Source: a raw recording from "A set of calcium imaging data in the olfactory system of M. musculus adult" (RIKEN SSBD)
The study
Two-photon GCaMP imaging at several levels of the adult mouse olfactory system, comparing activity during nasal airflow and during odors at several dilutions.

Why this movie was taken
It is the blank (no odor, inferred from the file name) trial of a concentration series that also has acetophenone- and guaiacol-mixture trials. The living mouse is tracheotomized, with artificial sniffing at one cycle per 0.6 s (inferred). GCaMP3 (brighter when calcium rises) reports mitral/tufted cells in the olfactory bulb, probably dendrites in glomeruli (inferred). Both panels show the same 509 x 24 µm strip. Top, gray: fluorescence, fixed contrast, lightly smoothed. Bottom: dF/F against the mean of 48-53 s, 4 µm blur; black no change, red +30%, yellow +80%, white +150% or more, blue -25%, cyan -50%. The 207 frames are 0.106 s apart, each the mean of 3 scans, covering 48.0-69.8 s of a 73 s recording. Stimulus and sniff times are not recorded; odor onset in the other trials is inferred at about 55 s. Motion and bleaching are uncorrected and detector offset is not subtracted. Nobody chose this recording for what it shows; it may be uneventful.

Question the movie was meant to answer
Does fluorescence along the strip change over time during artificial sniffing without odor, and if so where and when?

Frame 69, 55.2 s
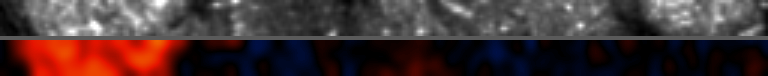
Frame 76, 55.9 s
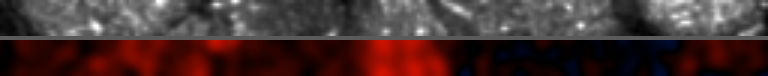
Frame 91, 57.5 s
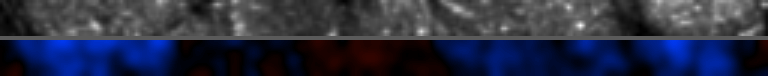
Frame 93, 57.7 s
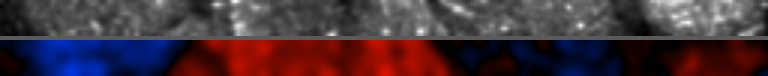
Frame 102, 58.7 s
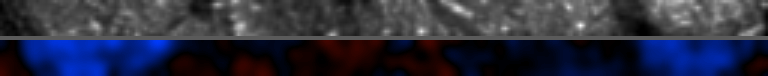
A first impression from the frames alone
One glomerulus-like territory fires at both the start and end of a presumed delivery window in a blank trial. Seen: GCaMP3 jumps from just below its mean to about +55% (locally +80%) at 55.2-55.4 s, then from about -10% to about +42% (locally +60%) at 61.2-61.4 s. Each pulse takes a single sniff, keeps to one territory and brightens the fine structure in place. Starting from the level just before, the two increments are similar (about 55 and 50 points), so the intervening suppression lowered the starting level without clearly weakening the volley. Established: sensory neurons can respond to pressure as well as odor. Inference: these dendrites report a change in flow or pressure in either direction, an on/off response rather than a response to a chemical level. The notes report similar timing in odor trials of this strip, which makes chance unlikely and means odor trials may contain a component that is not odor. The spacing of about 6 s is ten sniff periods, so fixed valve timing and sniff gating cannot be told apart here.

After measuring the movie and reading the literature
Blank-trial glomerulus flashes at both presumed line switches
In the single no-odor trial available, one patch of a mouse's smell-processing brain area flashed for one sniff at about the times odor starts and stops in four sister trials, probably because an air line was switched; whether it sensed flow, pressure or a trace smell was not tested.

The cause is untested: there is one blank, no valve or pressure log and no line-disconnected control. What is seen is firm. In 1 of 1 blank, the left territory, probably one glomerulus, rises 64 points at 55.1-55.4 s and 60 points at 61.1-61.4 s, against 11.6 +/- 4.0 in 33 other sniffs. Each pulse lasts one sniff, keeps the same map (0.946) and appears in both panels without motion.

The wider reading needs the other movies. An off pulse above the territory's own recent and pre-stimulus maxima is present in 4 of 4 odor movies, though about half as large (25-33 points). The on pulse is also in 4 of 4, but odor could cause it there, so these movies do not prove a non-odor part. Aligned, its fine map inside the territory resembles the blank's (0.78-0.94), which shows the same structure, not the same cause. In 5 of 5 movies, onset keeps one sniff phase within 0.04 s while absolute time varies by 0.47 s. The response therefore waits for a sniff, which the blank alone could not show. Off timing is looser (0.20 s).

Three measurements narrow the first report. The middle territory joins the on pulse (37 against a maximum of 20) and stays raised during the window, so the blank contains a lasting change as well as two events. The suppression between pulses is partly drift, since the level is still -8.0 afterwards, against -12.1 in the window. And the neighbor at x 240-340, which I first counted as raised, overlaps its own baseline.

The most likely explanation is switching of an air line (85%, inference). What is sensed stays open. The tested odors alone are unlikely: blank and odor maps differ and the most odor-driven territory is silent. Other vapors, humidity or a lasting flow step remain. A brief pressure jolt fits less well if the valve time is fixed; if valves are triggered by the sniff, that argument falls. Rebound cannot make the on pulse.

The probable source paper could not be opened, and this trial may be plotted there. The nearest result I opened, PMC6768483, reports clean-air and vacuum switching driving particular glomeruli through pressure, in sensory axons and with opposite signs. What is left as new is same-sign excitation at both presumed switches, in one territory of one mouse. Its use is as a caution: first-sniff and offset responses of this territory should be compared with blanks. Repeated blanks with logged valves, switch intervals that are not multiples of 0.6 s, and a stopped sniff pump would decide.

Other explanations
(1) Trace odor or line vapor, about 35-40%. For: sniff-gated; selective; lasting change in the middle territory. Against: the blank map does not match the odor trials (shift-corrected window maps r -0.42 to 0.41; whole-strip first-sniff maps 0.16-0.34), and the most odor-driven territory (109-130 in odor trials) gives 13 in the blank against its own maximum of 28. This speaks against the tested odors as sole source, not against other vapors or humidity.
(2) Flow or pressure, about 35%. For: published precedent (PMC6768483). Against: a brief jolt acting directly should follow a fixed valve, not wait for the sniff (void if valves are sniff-triggered); the right territory, with the largest ordinary sniff modulation (9.1), does not respond.
(3) Off pulse as rebound, 10-15%. Against: the on pulse has no preceding suppression and is as large, and much of the apparent suppression does not recover.
(4) Chance, about 5%: only one blank, and small spontaneous bursts occur in another territory (51.8, 53.6 s); but none of 33 other sniffs reaches a third of the pulses and timing matches 4 of 4 other movies.
(5) Motion or display artefact, under 1%.

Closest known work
Nearest, opened: PMC6768483. Same: with clean air, particular glomeruli respond when flow/vacuum is switched, and post-odor responses are traced to pressure. Different: OSN axons, lateral bulb, freely breathing, opposite signs for opposite pressure changes, no positive response in the dorsal bulb. Left as new: same-sign, single-sniff excitation at both presumed switches in presumed M/T dendrites, n = 1 blank. Others opened: PMC3578271, separate ON and OFF juxtaglomerular cells to odor; PMC12506969, airflow discrimination, cites glomerulus-specific mechanosensation; PMC13116878, cites airflow responses in about half of glomeruli; PMC8059884, diverse odor dynamics of input to M/T cells. Not available: PMC6596515.

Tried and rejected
Motion, saturation, repeated frames. Tested odors as sole source (shift-corrected). My earlier fine-map mismatch (r about 0.5) was an 11-12 px offset between recordings; aligned, 0.78-0.94. Narrowed after checking: the tonic rise at x 240-340 (window 1.8 to 11.8, pre -8.0 to 10.0) overlaps its baseline, so I no longer count it; suppression is partly drift. Averaging: each frame is a mean of 3 scans, dF/F has 4 um blur, baseline is 48-53 s. These can soften edges and timing below 0.1 s, and the fixed baseline turns slow drift into apparent suppression, but cannot make a 60-point rise confined to one territory over about 4 frames, also seen in the gray panel. The excerpt (48.0-69.8 of 73 s) hides any earlier pulses; that was not tested. The blank is brighter (gray mean 81 vs 47), so amplitudes across movies are not strictly comparable.

